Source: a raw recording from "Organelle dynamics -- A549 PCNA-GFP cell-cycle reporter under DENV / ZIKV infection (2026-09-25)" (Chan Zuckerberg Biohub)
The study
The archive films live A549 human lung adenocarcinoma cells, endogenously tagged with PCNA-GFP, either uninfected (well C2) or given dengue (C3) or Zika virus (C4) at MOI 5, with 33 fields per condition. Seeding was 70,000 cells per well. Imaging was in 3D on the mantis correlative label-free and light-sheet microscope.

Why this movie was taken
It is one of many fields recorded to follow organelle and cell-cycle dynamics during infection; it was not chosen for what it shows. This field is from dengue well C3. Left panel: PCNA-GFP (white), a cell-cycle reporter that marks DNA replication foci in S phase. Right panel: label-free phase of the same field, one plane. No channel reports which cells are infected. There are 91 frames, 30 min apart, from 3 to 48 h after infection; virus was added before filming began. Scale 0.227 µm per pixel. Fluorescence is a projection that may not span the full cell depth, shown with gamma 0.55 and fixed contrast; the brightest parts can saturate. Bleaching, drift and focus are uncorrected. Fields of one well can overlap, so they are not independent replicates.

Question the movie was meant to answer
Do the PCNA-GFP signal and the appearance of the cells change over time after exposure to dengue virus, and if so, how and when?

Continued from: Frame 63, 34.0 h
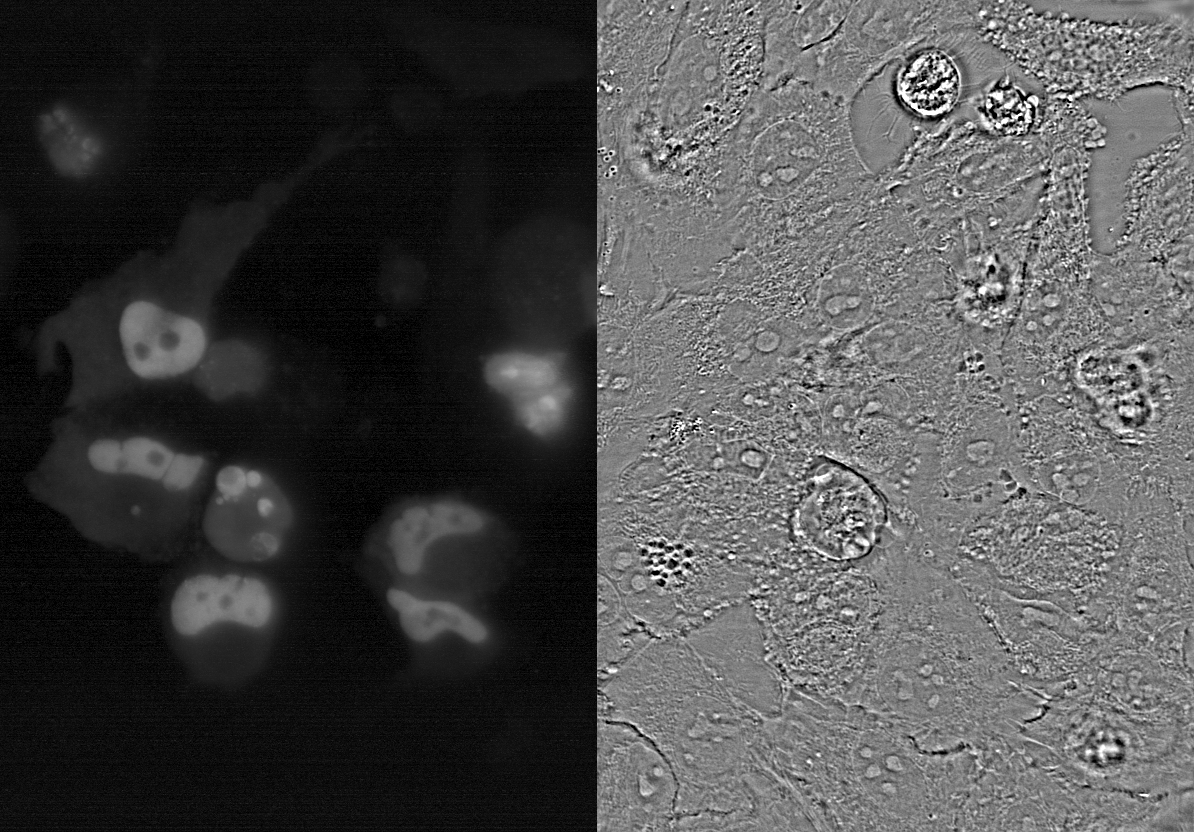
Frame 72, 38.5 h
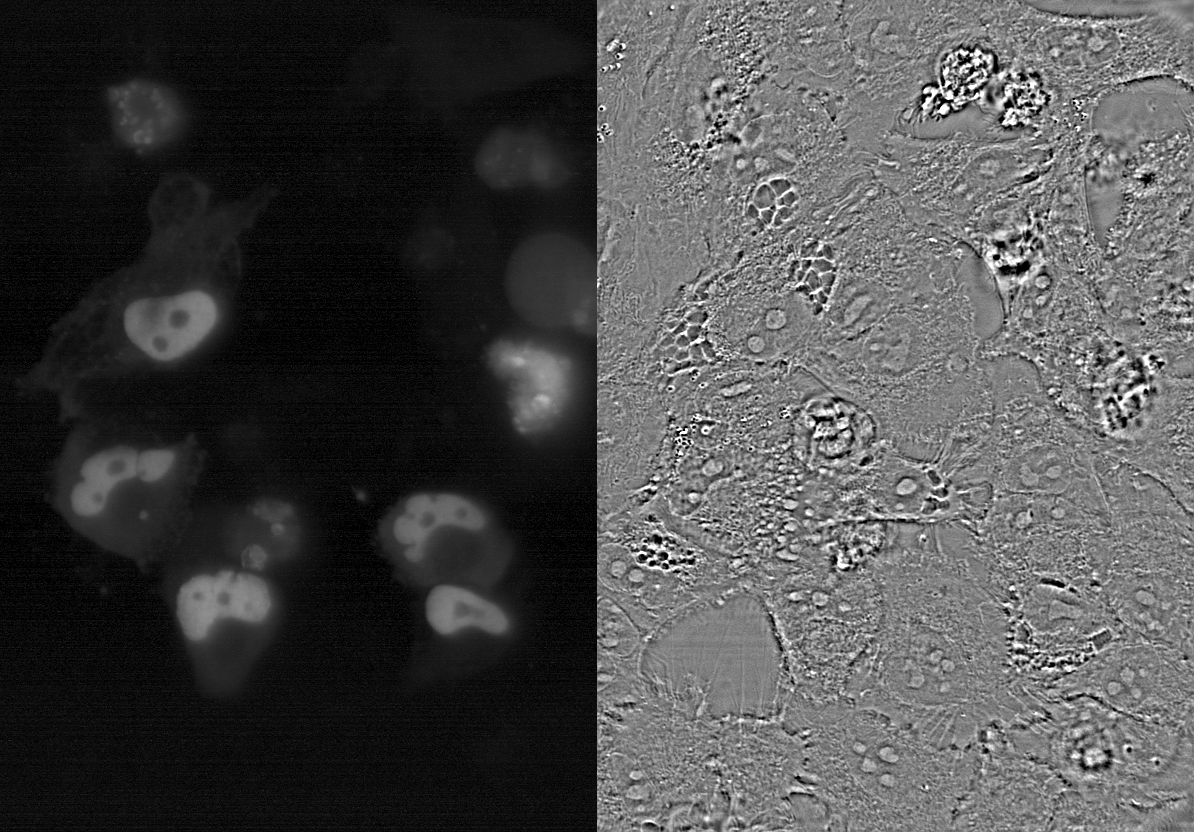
The upper surviving daughter vacuolates again and more severely. From about 35.5 h, swollen, tightly packed vacuoles cluster in its cytoplasm and exclude PCNA. By 38.5 h the clamp outlines a meshwork and a rounded lobe around them. Its nucleus stays smooth. A PCNA-poor neighbour also gains vacuoles by 35.5 h, which ring its nucleus by about 37 h before the cell contracts onto retraction fibres. ER or endosomal swelling is plausible: dengue activates the ER stress response in A549 cells (PMC2045667), but nothing here shows that these cells are infected.

No surviving bright nucleus forms S-phase foci, about 24 h after the upper daughter's division and 17 h after the newest pair's. The long-replicating cell, smooth for about 9.5 h, has probably stalled in G2 or exited the cycle.

The second dying daughter loses its diffuse PCNA, leaving dim, shell-like nuclear fragments: completed secondary necrosis. The upper-gap sphere loses refractility by 38 h, probably by rupture. Near the lower gap, a cell rounds at 38 h and is flat by 38.5 h, possibly after division.

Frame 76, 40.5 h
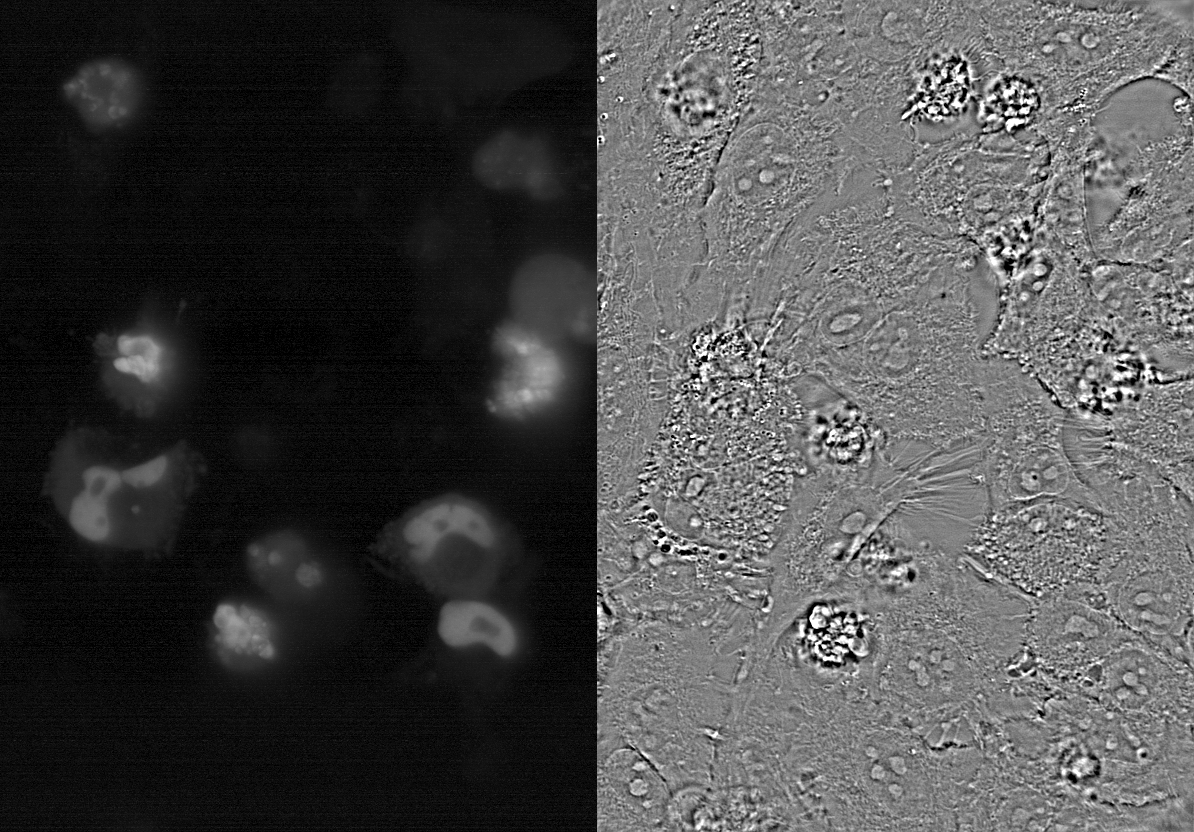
Two more PCNA-bright cells collapse. The long-replicating cell keeps a smooth, crescent-shaped nucleus through 39.5 h. By 40 h it has contracted into a granular, blebbed ball with a small, bright nucleus, which breaks into clustered bright lobes by 40.5 h, an apoptosis-like death. It never visibly divided, having held unloaded PCNA for about 11 h, so its stalled G2 or cycle exit ended in death.

The vacuolated upper daughter follows, about 26 h after division. Its nucleus is still smooth at 40 h, but within 30 min it is condensed and folded and the vacuolated cytoplasm has retracted, leaving fibres. Whether this is apoptosis or another death is not yet clear. Renewed vacuolation preceded collapse by about 5 h, perhaps as part of a lethal ER or endosomal stress. Three of the four first daughters have now collapsed.

The last one and the newest pair stay without foci, and the pair's upper nucleus still curves around its PCNA-poor zone. Neighbours spread over the lower gap by 40 h, so the sheet can still repair itself. Late death fits dengue, but without an infection marker that remains unproven.

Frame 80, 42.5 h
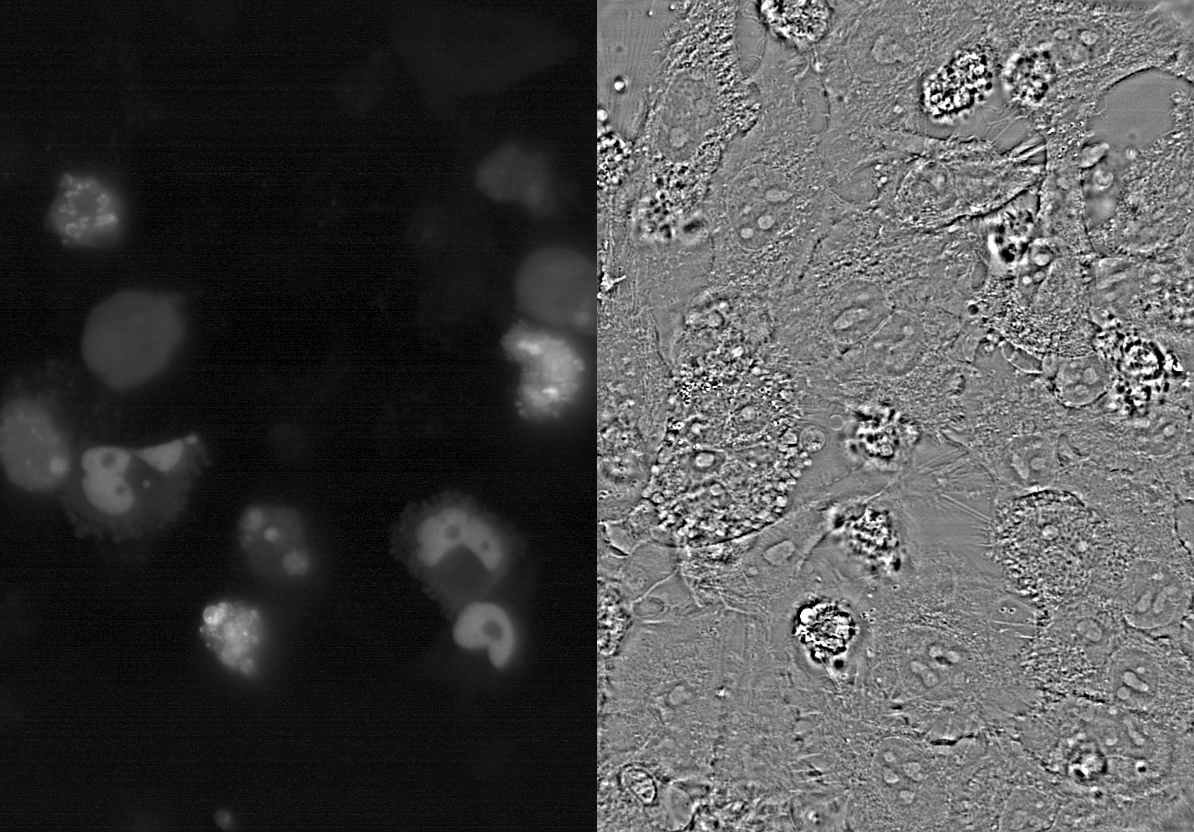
The vacuolated upper daughter goes from nuclear collapse to probable lysis within an hour. By 41 h its folded nucleus is gone and PCNA fills a spiky body evenly; by 41.5 h that body is larger, smooth and dim, and stays so. Mitosis would also release the clamp, but no plate or daughters appear and the cell lacks a refractile, rounded outline. Nuclear rupture and necrotic swelling fit better. The long-replicating cell instead keeps bright nuclear lobes in a refractile body, the slower apoptotic pattern.

The last first-generation daughter becomes more coarsely vesicular, with a scalloped PCNA margin, resembling the upper daughter before collapse. It remains without foci about 28 h after division. The newest pair is also still out of S phase, with its lower nucleus now hooked.

PCNA-positive bodies shift beside living cells, probably as loosely attached remains. Neighbours cover more of the lower gap. Dengue remains a possible, unproven cause.

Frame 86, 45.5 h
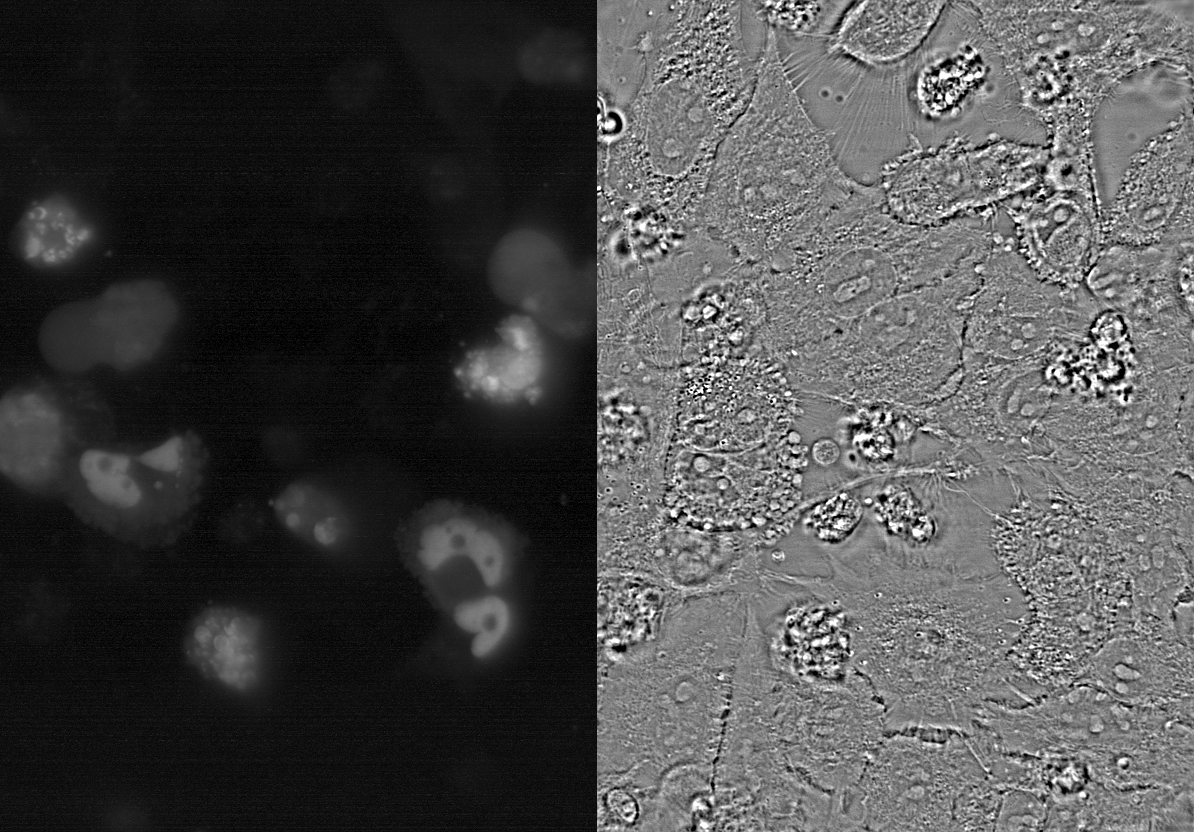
Dying remains and living, dividing cells now share the sheet, and new gaps open. Near the upper gap, a PCNA-poor cell shortens into a bead-edged strip by 45 h. By 45.5 h another at the top has pulled in smoothly on retraction fibres over bared substrate, which looks like mitotic rounding rather than injury. The central gap also opens, so local loss of cover is outpacing repair there.

The long-replicating cell probably lyses from about 44 h, roughly 4 h after its collapse: its bright nuclear lobes fade into an enlarged, granular, less refractile body, consistent with secondary necrosis. The dim upper daughter becomes bilobed by 45 h but reforms no PCNA-rich nuclei, supporting a deforming, ballooned remnant over mitosis.

The last first daughter has not collapsed, but large vesicles now bead its margin and its nucleus narrows. It lacks S-phase foci 31 h after division, as does the newest pair after 24 h, whose upper nucleus still curves around a PCNA-poor zone. The strip and the remains fit late dengue cytopathology, but infection is unmarked and accumulated imaging stress is also possible.

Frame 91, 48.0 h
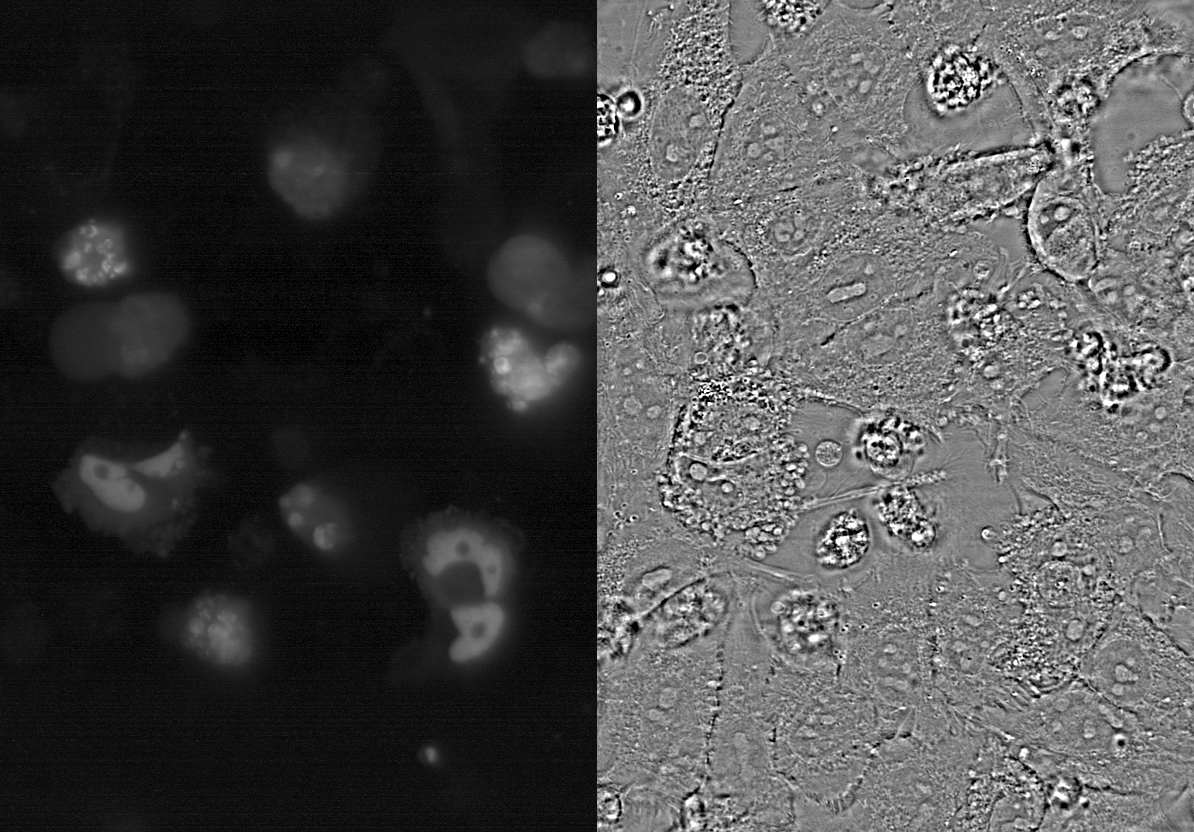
Division persists to the end of the movie, alongside accumulated death. At 46 h one PCNA-poor cell near the upper gap and another in the lower sheet round up smoothly on retraction fibres. By 46.5 h the upper one has formed two spreading daughters; the lower one has flattened, probably also after division. The contracted cell at the top respreads and its gap narrows, as expected after mitosis. The bead-edged strip stays contracted, however, and a granular PCNA-poor body appears centrally, possibly another death.

A dim PCNA-filled body appears abruptly near the upper gap at 47 h, as one at the left edge vanishes: probably drifting remains.

The last first daughter survives, vesicular and without foci about 33 h after division, like the newest pair after 26 h. PCNA-bright cells thus progressed from S phase and mitosis to prolonged non-replication, often death. In three uninfected fields imaged the same way, many PCNA-bright daughters instead re-entered S and most cells stayed intact, so light and tag alone are unlikely to explain it. Infection is unmarked and each condition is one well, so dengue is the likelier cause but not a demonstrated one.

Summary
PCNA loads at replication forks and is unloaded when DNA synthesis ends, so its pattern follows each A549 cell's cycle. Four PCNA-bright cells replicated early; one visibly entered S phase at 4–4.5 h. The two oval nuclei finished by 10.5–11 h, entered mitosis near 14 h and gave four daughters by 14.5 h. A third cell finished at 18.5 h and divided at 21–21.5 h. The fourth finished most replication by about 19 h, kept faint rim specks, reloaded puncta at 26.5–28.5 h, and never visibly divided. The two S phases that could be timed best, about 14.5 h and at least 15.5 h, are close to the 12.5–15 h of four uninfected cells.

No daughter then showed clear S-phase foci, for up to 33 h after division. Three first-generation daughters collapsed, at 22.5, 30 and 40.5 h, and the undivided cell at 40 h. Nuclear condensation or fragmentation usually preceded swelling and PCNA leakage, suggesting apoptosis followed by secondary necrosis; the last daughter to die, vacuolated beforehand, seemed to lyse more directly. PCNA-poor neighbours kept dividing to 46–46.5 h, and most of the sheet stayed attached despite new gaps.

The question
Partly answered. PCNA and cell appearance do change after exposure. Bright cells show replication foci at 3 and 15.5 h, but smooth, non-replicating nuclei at 24.5 and 34 h. By 48 h the survivors are vesicular with bent nuclei, amid granular, PCNA-positive remains. Early cycling was not visibly blocked; death became clear from about 22.5 h and accumulated later.

Other fields of the dataset sharpen this. In three uninfected fields, filmed with the same timing, many PCNA-bright daughters re-entered S phase, one about 5.5 h after division, and several were replicating at 48 h. Few looked dead, though one uninfected daughter also stayed smooth for over 30 h. In two more fields of the dengue well, PCNA-bright cells also collapsed, mostly between about 20 and 44 h. Imaging light or the tag alone is therefore an unlikely cause. Granular texture by phase is a weaker sign, since it also rose in uninfected fields. The movie still cannot show that dengue killed these cells: infection is unmarked, each condition is one well whose fields may overlap, and few cells were traceable.

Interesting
1. PCNA-bright cells stopped replicating and often died while PCNA-poor neighbours divided. Uninfected bright cells mostly kept cycling, so brightness is not lethal by itself; bright cells may be more sensitive to infection, or more often infected. The contrast is fairly clear, the cause unknown. Compare sorted bright and dim cells across light doses, with and without virus, staining for p21 and viral antigen.

2. In the newest pair, a rounded PCNA-poor zone appeared beside the upper nucleus at about 22–24 h, within 3 h of division, and persisted to 48 h with the nucleus curved around it. Flaviviruses concentrate ER in perinuclear compartments (PMC10754076), but failed abscission or crowding is possible, and uninfected nuclei can be lobed too. The bending is clear; its link to viral membranes is a guess. Test with ER, membrane and lysosome markers, plus dsRNA or NS3 staining.

3. The undivided cell reloaded PCNA briefly about 7.5 h after its main replication ended, then held it smooth for about 11 h until death. Repair or unfinished replication might have blocked mitosis. This is one cell, and focus could contribute, so confidence is low. Test with EdU, γH2AX and a cyclin reporter.

